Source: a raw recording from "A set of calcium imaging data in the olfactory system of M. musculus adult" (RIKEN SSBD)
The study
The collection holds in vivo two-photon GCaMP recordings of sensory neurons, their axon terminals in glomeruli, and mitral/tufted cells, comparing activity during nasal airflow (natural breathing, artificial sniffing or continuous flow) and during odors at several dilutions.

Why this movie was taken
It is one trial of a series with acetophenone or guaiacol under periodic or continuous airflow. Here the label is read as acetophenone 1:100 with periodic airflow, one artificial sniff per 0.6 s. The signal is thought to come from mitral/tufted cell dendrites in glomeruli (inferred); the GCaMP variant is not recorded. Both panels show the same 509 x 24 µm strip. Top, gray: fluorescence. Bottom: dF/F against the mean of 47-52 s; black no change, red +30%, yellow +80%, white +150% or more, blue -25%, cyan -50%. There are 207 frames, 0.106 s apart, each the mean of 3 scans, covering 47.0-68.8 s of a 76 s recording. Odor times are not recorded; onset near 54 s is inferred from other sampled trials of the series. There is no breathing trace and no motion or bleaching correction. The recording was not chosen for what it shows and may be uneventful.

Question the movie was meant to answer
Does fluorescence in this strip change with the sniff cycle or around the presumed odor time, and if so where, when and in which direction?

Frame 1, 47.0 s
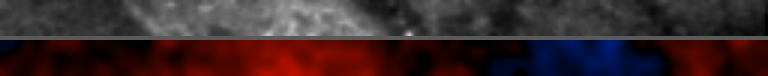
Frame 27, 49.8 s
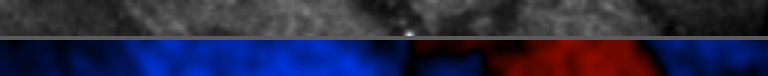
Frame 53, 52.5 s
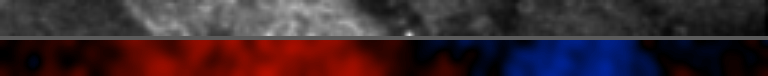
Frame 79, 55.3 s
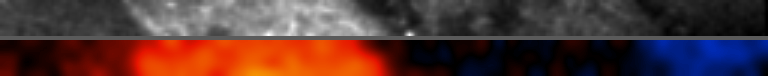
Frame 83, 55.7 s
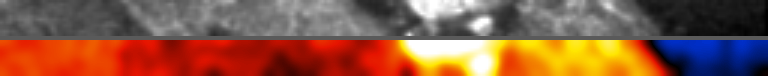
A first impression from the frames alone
The bright glomerulus may have an internal activity sequence: the inner column rises first and the outer part falls last. Seen: in frames caught on the upstroke (48.2, 62.0, 62.6, 63.7, 66.7 s), a central column is already above its mean while much of the territory is at or below it. In frames caught on the decline (55.0, 56.3, 58.1, 65.2, 68.8 s), the outer part is still at or above its mean while the inner part is near or below it. The same order appears before, during and after presumed odor, so it is not just an odor effect. The notes treat this territory as one unit. Known: tufts of one glomerulus are usually strongly synchronised. Inference: there may be two abutting glomeruli, separate mitral and tufted tufts with different latency or decay, or uneven sensory input within one glomerulus. A travelling intraglomerular phase gradient would be unusual. Different clearance rates or mixing with flank signal could give part of it.

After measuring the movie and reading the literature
Fixed small timing differences inside one smell glomerulus
In the one mouse glomerulus-like territory imaged here, the bright central column rises and falls about 11-20 ms before the outer part of the territory during rhythmic sniffs or odor pulses, in 14 of 14 recording epochs from six trials; the cause is untested.

What could not be shown comes first. Nothing in these files identifies cells, a glomerular boundary or axial movement, so the cause is untested. Without a pulsed drive the timing difference could not be measured: four spontaneous stretches gave -1, +44, -7 and +54 ms with errors of 35-55 ms. All six trials show one field in one animal.

A glomerulus is usually treated as one unit, whose output-cell tufts share sensory input and are strongly synchronised. The first reader suspected that in the bright territory a central column brightens first in each cycle and the outer part fades last. Under rhythmic drive this is real. The column leads in 14 of 14 movie-epochs and in 54 of 54 two-cycle windows, by 17-20 ms before odor and 11-14 ms during and after it. Rise and fall are both shifted. Two of the movies have continuous airflow, where only the odor is pulsed. Most, not all, of the reader's frames show it: frame 187 does not, and the tissue toward the gap is not raised in several upstroke frames.

It is a patchwork rather than a sequence. A straight gradient explains under a third of the timing map, while the leftover pattern repeats at r = 0.82-0.90. Early and late pixels picked in one epoch keep their order in 13 of 13 others.

Averaging three scans per frame could not have made it: simulation gives zero lag within 1 ms, and gamma and clipping barely matter. Horizontal averaging of line scans is safe, but the vertical slope is probably scan timing. Re-registering the frames leaves the map unchanged. Focus remains open, since a bright dot that should be inactive varies 3-16% with the rhythm. Brighter, larger signals tend to lead; matching them leaves 9-19 ms.

At first odor the outer part is 6-17 ms later, and after odor it decays more slowly, in 6 of 6 movies, each a single event without error bars. Fixed slower clearance predicts only 1.3-5.4 ms.

The favoured inference is that patches are dominated by different sister mitral/tufted cells. Nearest known is PMC6597857, where sister tufted cell bodies differ in onset by 45 ms SD. Microdomains are known in sensory axons by odor tuning (PMC6265328). Two abutting glomeruli remain possible: the territory is about 150 µm wide (median diameter 77.5 µm), although no border is seen. What is left as new is the repeatable spatial timing map in tuft neuropil of this one territory. The source paper was not available.

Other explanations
Two abutting glomeruli, or one with mixed input (about 20%). For: about 150 µm wide along the strip against a median effective diameter of 77.5 µm (PMC12686850); timing changes steeply near x = 77 before odor; weak two-block pattern in 150. Against: no visible dark border, no consistent correlation dip, patches on both sides. Depth imaging would decide.

Calcium clearance or indicator kinetics only (about 15%). Slower outer decay in 6/6. A fixed first-order clearance predicts only 1.3-5.4 ms and an epoch-independent lag, whereas the lag map during odor is 0.50-0.61 of that before. Local nonlinear kinetics are not excluded.

Motion or focus (about 5-10%). In-plane: common locked shift is 0.064 px or less; re-registering changes the lag by 0.2 ms or less and the map correlates at 1.00 with the original in 14/14 epochs. A separate per-region estimate gave up to 0.13 px. Against my reading: the small bright dot, which should be inactive, is modulated 3-16% at the sniff rhythm, which may be neuropil contamination or small axial movement; focus is therefore not excluded. The lag map hardly follows brightness gradients (rho 0.15 or less).

Signal size. Brighter and larger-amplitude pixels tend to lead (rho -0.15 to -0.45). Matching brightness, amplitude, gradient and row reduces the lag in most epochs but leaves -8.7 to -18.8 ms in 14/14.

Flank or gap mixing (below 5%). Subtraction leaves -10.9 to -22.9 ms.

Scan timing. It explains the vertical slope of about 1.5 ms per row, which was removed; along x it cannot exceed about one line time.

Travelling wave. Not supported as a simple gradient.

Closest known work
Nearest: PMC6597857 (opened), Short & Wachowiak 2019: artificial inhalation with GCaMP6f in mouse; sister superficial tufted cells of one glomerulus differ in onset latency (SD 45 ms, 14 glomeruli) and time to peak (SD 123 ms). Same: timing diversity inside a glomerulus under controlled sniffs. Differs: cell bodies, odor at 0.25 Hz, larger spread, no spatial map. Left as new here: a repeatable spatial timing map within the tuft neuropil, in one territory.

PMC6265328 (opened): two-photon microdomains inside single glomeruli, about 5% of glomeruli in OMP+/- mice and in OMP+/+ mice with GCaMP3; sensory axons, defined by odor tuning, not timing.

PMC6397951 (opened): juxtaglomerular cells of one glomerulus have onset latencies within several tens of ms; no neuropil map.

PMC5890244 (abstract only): sister mitral/tufted cells of the M72 glomerulus have temporally diverse responses; spikes, no map.

PMC8270923 (opened): two sensitivity patterns within single Xenopus glomeruli, presynaptic.

PMC8059884 (opened) and PMC8578712 (opened): glutamate drive to tufts, described per glomerulus in the passages read.

PMC12686850 (opened): glomerulus sizes.

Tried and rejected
Smooth travelling gradient: 19-32% of map variance. Frame averaging, gamma, clipping: no effect of this size. In-plane motion: re-registration changes nothing. Flank or gap contamination and brightness matching: lag remains. Fixed clearance: 1.3-5.4 ms predicted. Border at x = 77 from spontaneous or residual correlation: inconsistent over 12 tests. Spontaneous lag: undecided, two of four opposite in sign. Right-hand glomerulus: weaker mosaic, split-half r 0.35-0.59 against 0.72-0.88, so generality is not claimed. Vertical slope assigned to line scanning.

